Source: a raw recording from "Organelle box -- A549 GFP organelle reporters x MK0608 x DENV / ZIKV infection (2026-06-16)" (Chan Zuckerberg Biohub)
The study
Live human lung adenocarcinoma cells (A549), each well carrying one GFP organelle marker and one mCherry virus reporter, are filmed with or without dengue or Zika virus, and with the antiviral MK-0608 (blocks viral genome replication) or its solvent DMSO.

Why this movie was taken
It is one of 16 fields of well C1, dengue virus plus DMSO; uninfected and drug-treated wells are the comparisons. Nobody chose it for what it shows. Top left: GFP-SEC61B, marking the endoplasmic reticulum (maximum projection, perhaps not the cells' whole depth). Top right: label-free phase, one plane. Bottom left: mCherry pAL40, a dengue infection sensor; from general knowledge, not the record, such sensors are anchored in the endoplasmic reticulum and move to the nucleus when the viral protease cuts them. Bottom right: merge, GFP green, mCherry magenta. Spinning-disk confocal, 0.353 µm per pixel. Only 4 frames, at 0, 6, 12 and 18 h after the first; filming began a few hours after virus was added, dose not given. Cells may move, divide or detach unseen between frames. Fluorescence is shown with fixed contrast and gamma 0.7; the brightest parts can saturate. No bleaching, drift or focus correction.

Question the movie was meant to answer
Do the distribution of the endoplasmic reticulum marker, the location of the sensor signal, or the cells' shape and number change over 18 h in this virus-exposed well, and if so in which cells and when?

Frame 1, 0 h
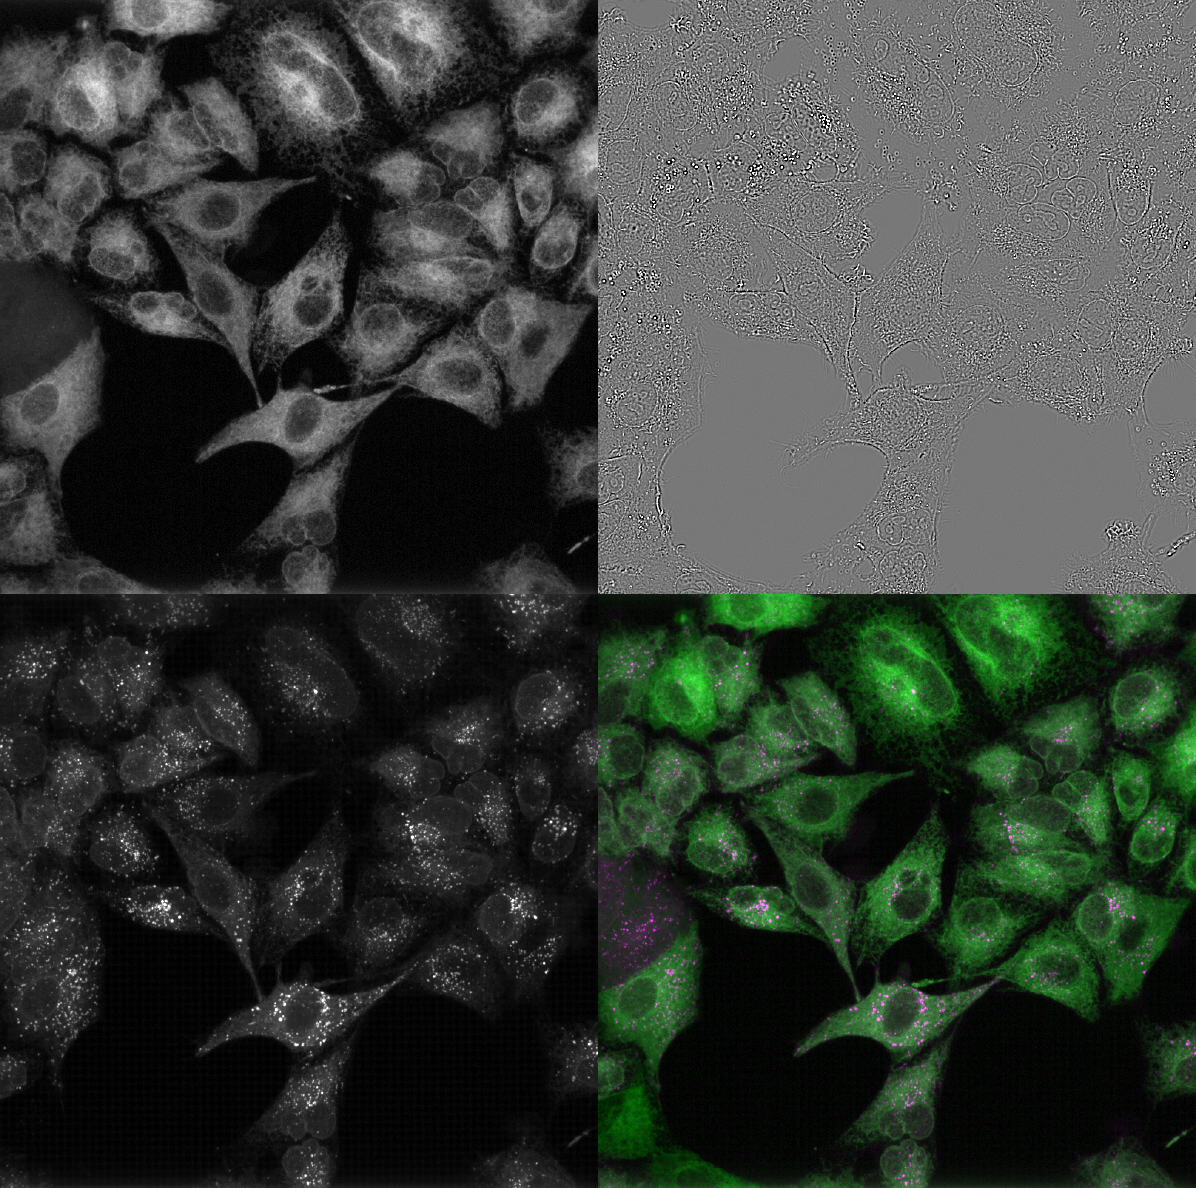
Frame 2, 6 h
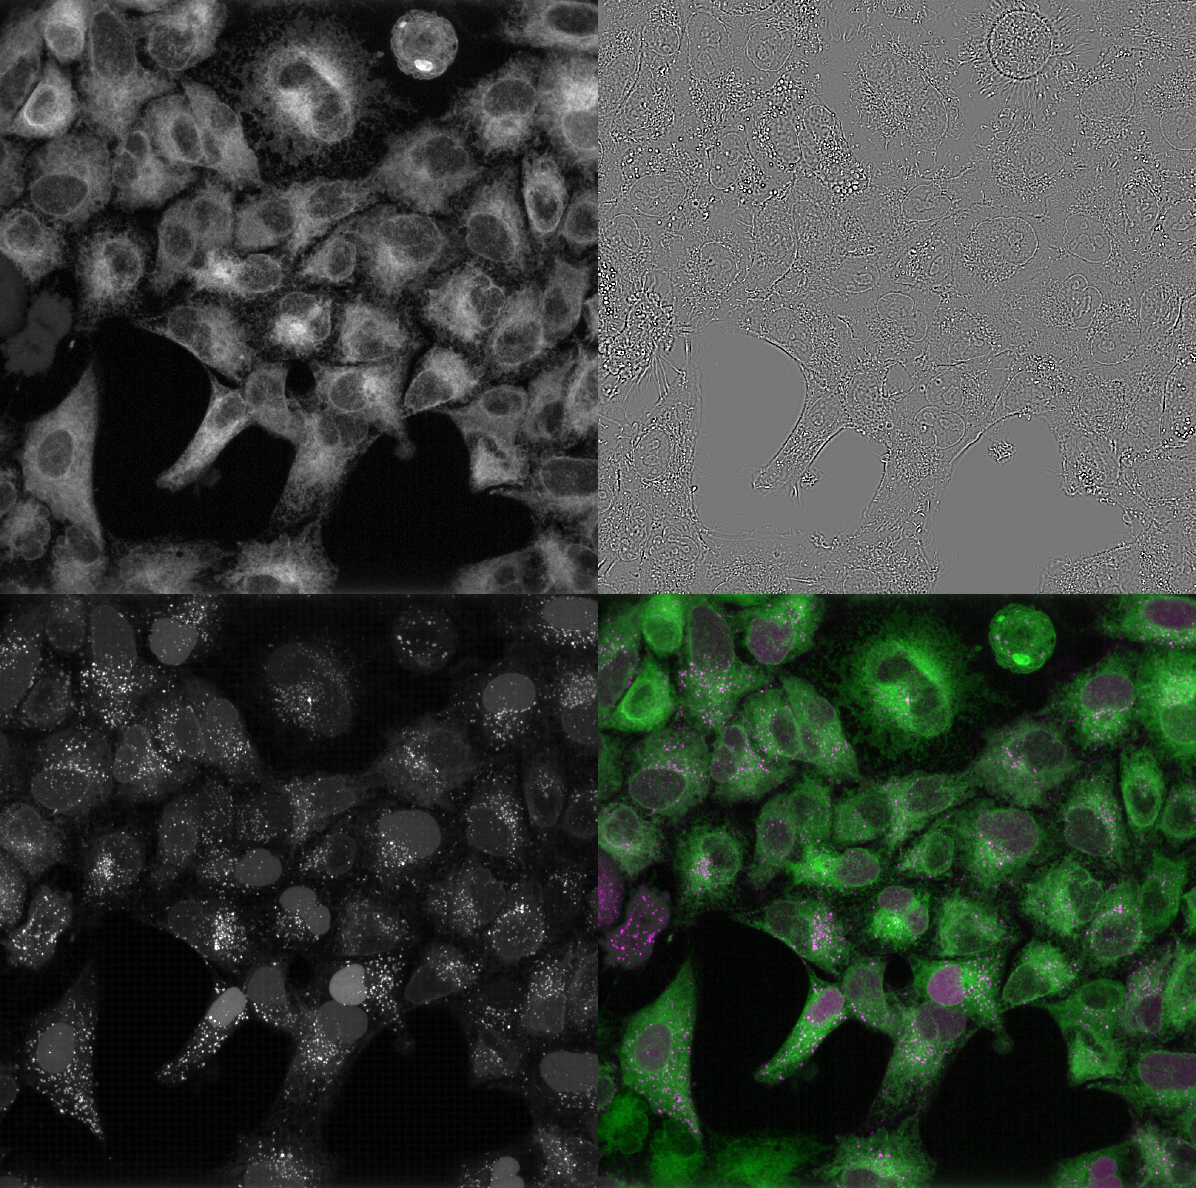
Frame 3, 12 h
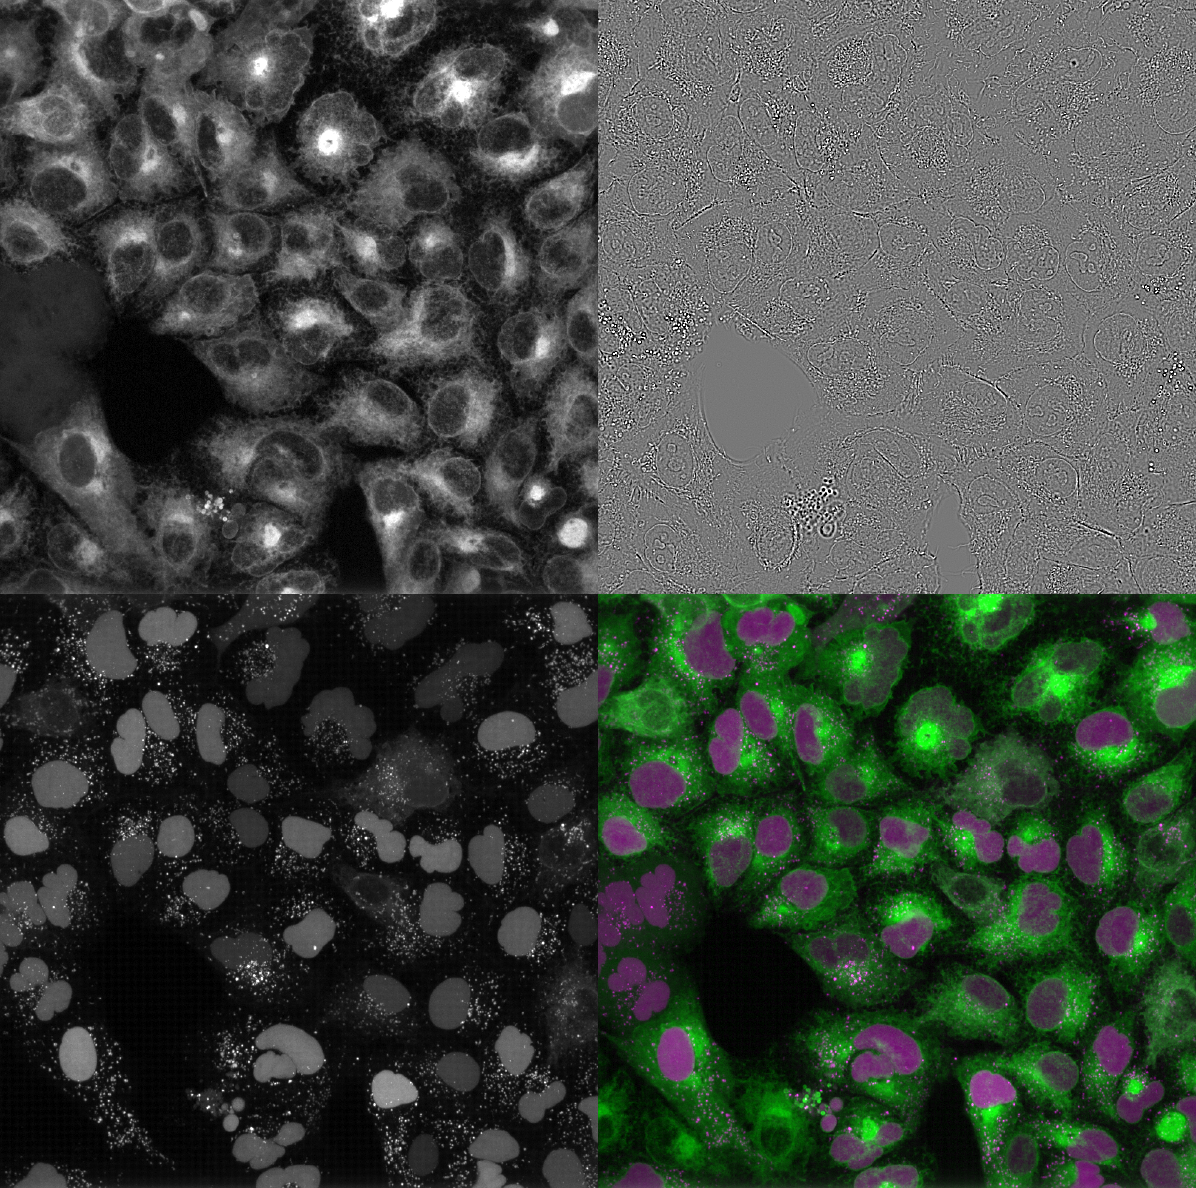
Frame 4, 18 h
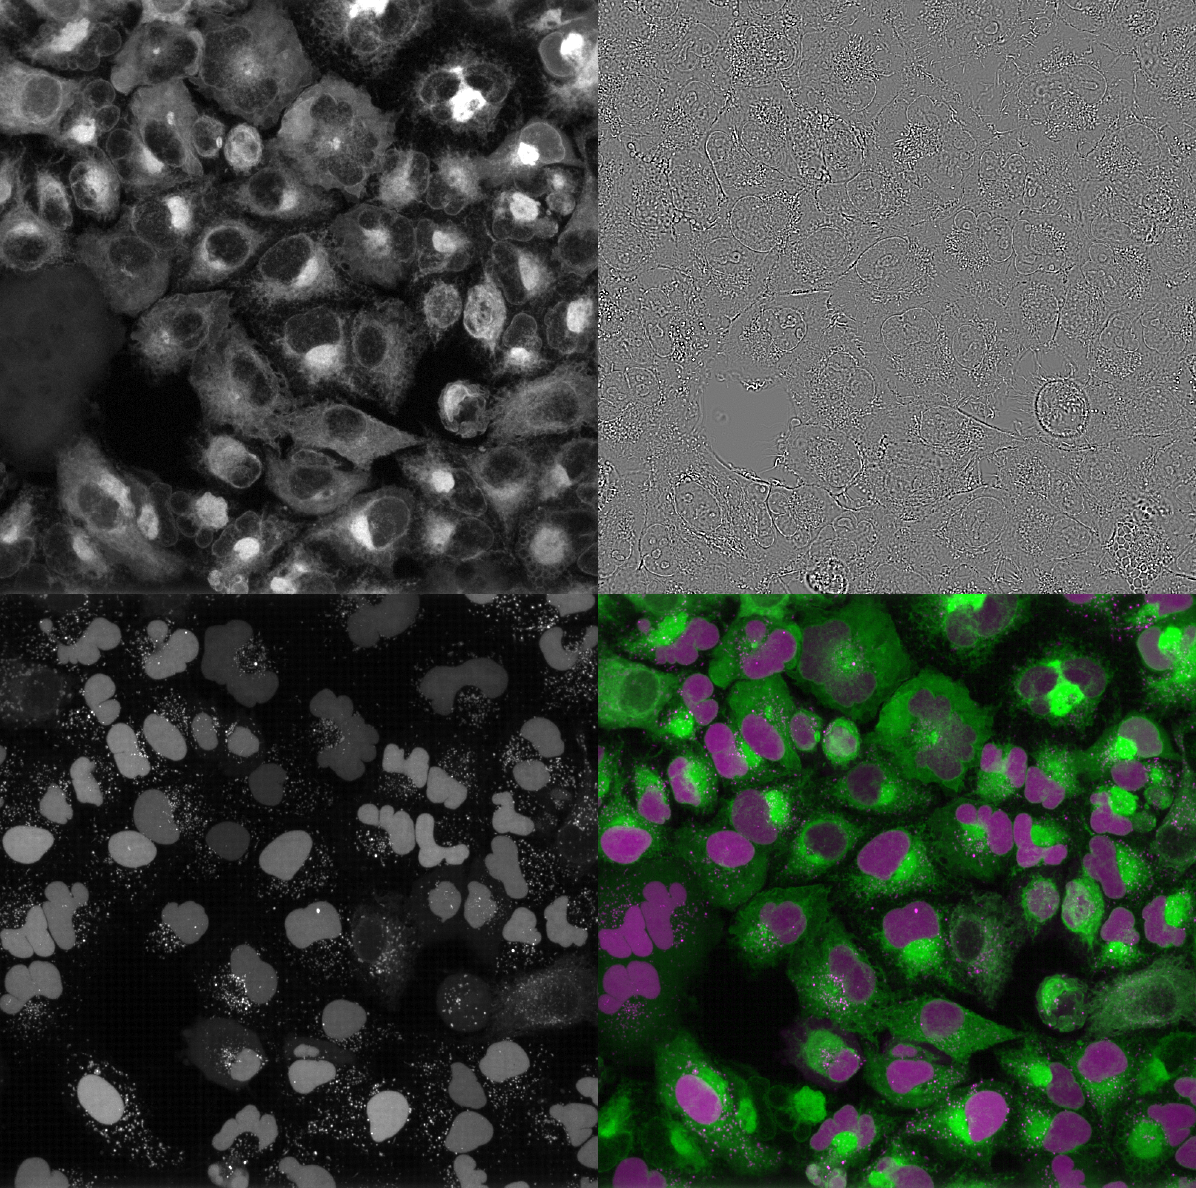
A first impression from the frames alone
ER patch disperses while the nucleus stays lobed. Seen: at 12 h each cell has a compact central SEC61B patch beside or within an indented nucleus; at 18 h cells at nearly the same sites are broader, the patch is largely gone and the nuclear lobes radiate around a small central spot. Inference: ER condensation may be reversible, and the lobes do not need a bright ER mass to persist. Their sensor signal is weak, so they may carry little viral protein, may have cleared it, or may simply express little sensor. Flattening could also lower the projected brightness without any real dispersal.

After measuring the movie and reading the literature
Infected cells lose their condensed ER patch
In a few cells of a dengue-exposed well, the bright clump of endoplasmic reticulum marker beside the nucleus at 12 h shrinks to a small spot by 18 h, while the cell looks broader and smoother and its nucleus stays lobed; why is untested.

The deciding tests, z-integration, tracking between frames, a second ER marker and viral staining, cannot be run on these data, so only the change in appearance is shown.

That change is real in the pixels for 2 of 2 named cells. At 12 h each holds a compact SEC61B mass in a notch of a lobed nucleus; at 18 h cells at the same sites are broader, with a small central remnant and smooth cytoplasm. Pixels above 0.5 fall about tenfold and sevenfold, and the GFP share within 5 µm of the peak halves. A neighbouring cell with equally weak sensor keeps its patch, and total patch area in the field rises, so field-wide dimming or defocus did not cause it. Three further cells in two of three other dengue fields show shrinkage, one clearly; one lacks detectable sensor and one keeps its peak. Five hand-picked cells against 176 patches detected at 12 h is a floor, from one well.

Could projection produce it? In part. Footprints grow by a third, depth is unknown, and a maximum projection does not conserve signal. Clustered granules and puncta in the notch argue against simple spreading. Against redistribution: A's peripheral median barely changes, its skirt was already smooth at 12 h, and B's total may include an overlapping cell.

The first reader's inferences need correction. Sensor is weak per area, but the nuclei are large and integrated sensor does not fall, so clearance is not indicated. Lobes without a bright patch are ordinary: they occur at 0 h and in both control fields, and here the notch still holds granules. Nuclear sensor also appears under the drug without large patches, so it does not measure replication; one drug field suggests that patches need replication.

I favour redistribution in a late infected state, but reversal is not shown. No fine network returns, so vesiculation, damage or marker release fit as well or better. Mitosis or slippage, and misidentification, especially of A, remain possible.

The record has no paper. Known work explains the start: Zika and dengue gather ER into a perinuclear, often toroidal mass that dents the nucleus. The nearest paper, PMC10754076, infers an irreversible trend. What is left as new is the shrinkage of an already central mass in a few cells; I found no report of it in the passages and abstracts reached. A modest lead that needs frequent z-stacks.

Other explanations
1. Flattening lowers projected brightness (about 15% as sole cause). For: outlines grow 34-39%; A's periphery is hardly brighter. Against: the 5 µm share halves; notch granules and puncta stay clustered. It probably contributes.
2. Mass moved outside the imaged depth (about 10%). For: projection depth is unknown. Against: neighbouring patches persist in the same frame, and similar losses occur in 2 other fields.
3. Different cells (about 10%, more for A). For: 6 h gap, A's nucleus changes side, and crowded cells move. Against: two rare large dim-sensor lobed nuclei at the same sites; the C_1_0 horseshoe recurs.
4. Mitosis or slippage between frames (about 10%). For: control mitotic cells have smooth, dispersed SEC61B, and nuclei enlarged. Against: one nucleus, cytoplasmic sensor near background, same organelle cluster. Not excluded.
5. Low viral load or clearance, as first proposed (about 10%). Against: integrated sensor does not fall, and equally dim cell C keeps its patch. For: 1 of 5 cells has no detectable sensor; nuclear sensor is a poor gauge of replication, since it also appears in the drug-treated field.
6. Saturation or display artefact (under 3%): clipping hides part of the loss.

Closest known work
Nearest: PMC10754076 (opened, passages): live imaging of Zika-infected cells with an ER marker; clusters grow, merge and converge into perinuclear compartments by about 28 h. Same: ER concentration beside the nucleus. Differs: passages read describe only centralisation; cluster division was 'hardly observed, implying the irreversible trend of ER centralization'. What is left as new: shrinkage of an already central mass in 5 cells, mechanism unknown.
PMC8699624 (opened, passages): Zika and dengue condense ER into a compact toroidal viroplasm around the centrosome with a concave bean-like nucleus. Explains the 12 h state, including B's hollow core. Differs: spontaneous loss not described in passages read; drug-induced microtubule loss yields extra viroplasm fragments.
PMC9640912 (opened, passages): live dengue reporter with ER marker; perinuclear ER signal rises with nuclear sensor. Same kind of assay; no dispersal in passages read.
PMC13517270 (opened, passages): NS3 alone builds a viroplasm-like ER structure; no spontaneous dispersal in passages read.
PMC11938384 (not opened, abstract): loss of peripheral ER structure and vesiculation in dying tumour cells given a peptide-lipid complex; possible analogue, no virus or prior patch.

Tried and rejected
Nearest-patch matching from 12 to 18 h left 8/43, 15/40, 14/44 and 9/49 patches unmatched in C6, C12, C5 and C0. Not a dispersal rate: A and B were counted as matched, and moving cells give false losses. Global shift estimates were unstable. Whole-frame smooth-texture fraction did not separate conditions, and control fields were if anything smoother (median 0.11 against 0.13-0.15 at 18 h), so smoothness is not specific to infection; only loss of a previous patch is informative. Automatic nuclear masks merged some neighbours; A and B were separate but include some puncta. No blinded or systematic tracking of all patches was done, and no further test was possible within the call limit. The literature search covered open PubMed Central only, by abstracts and selected passages.

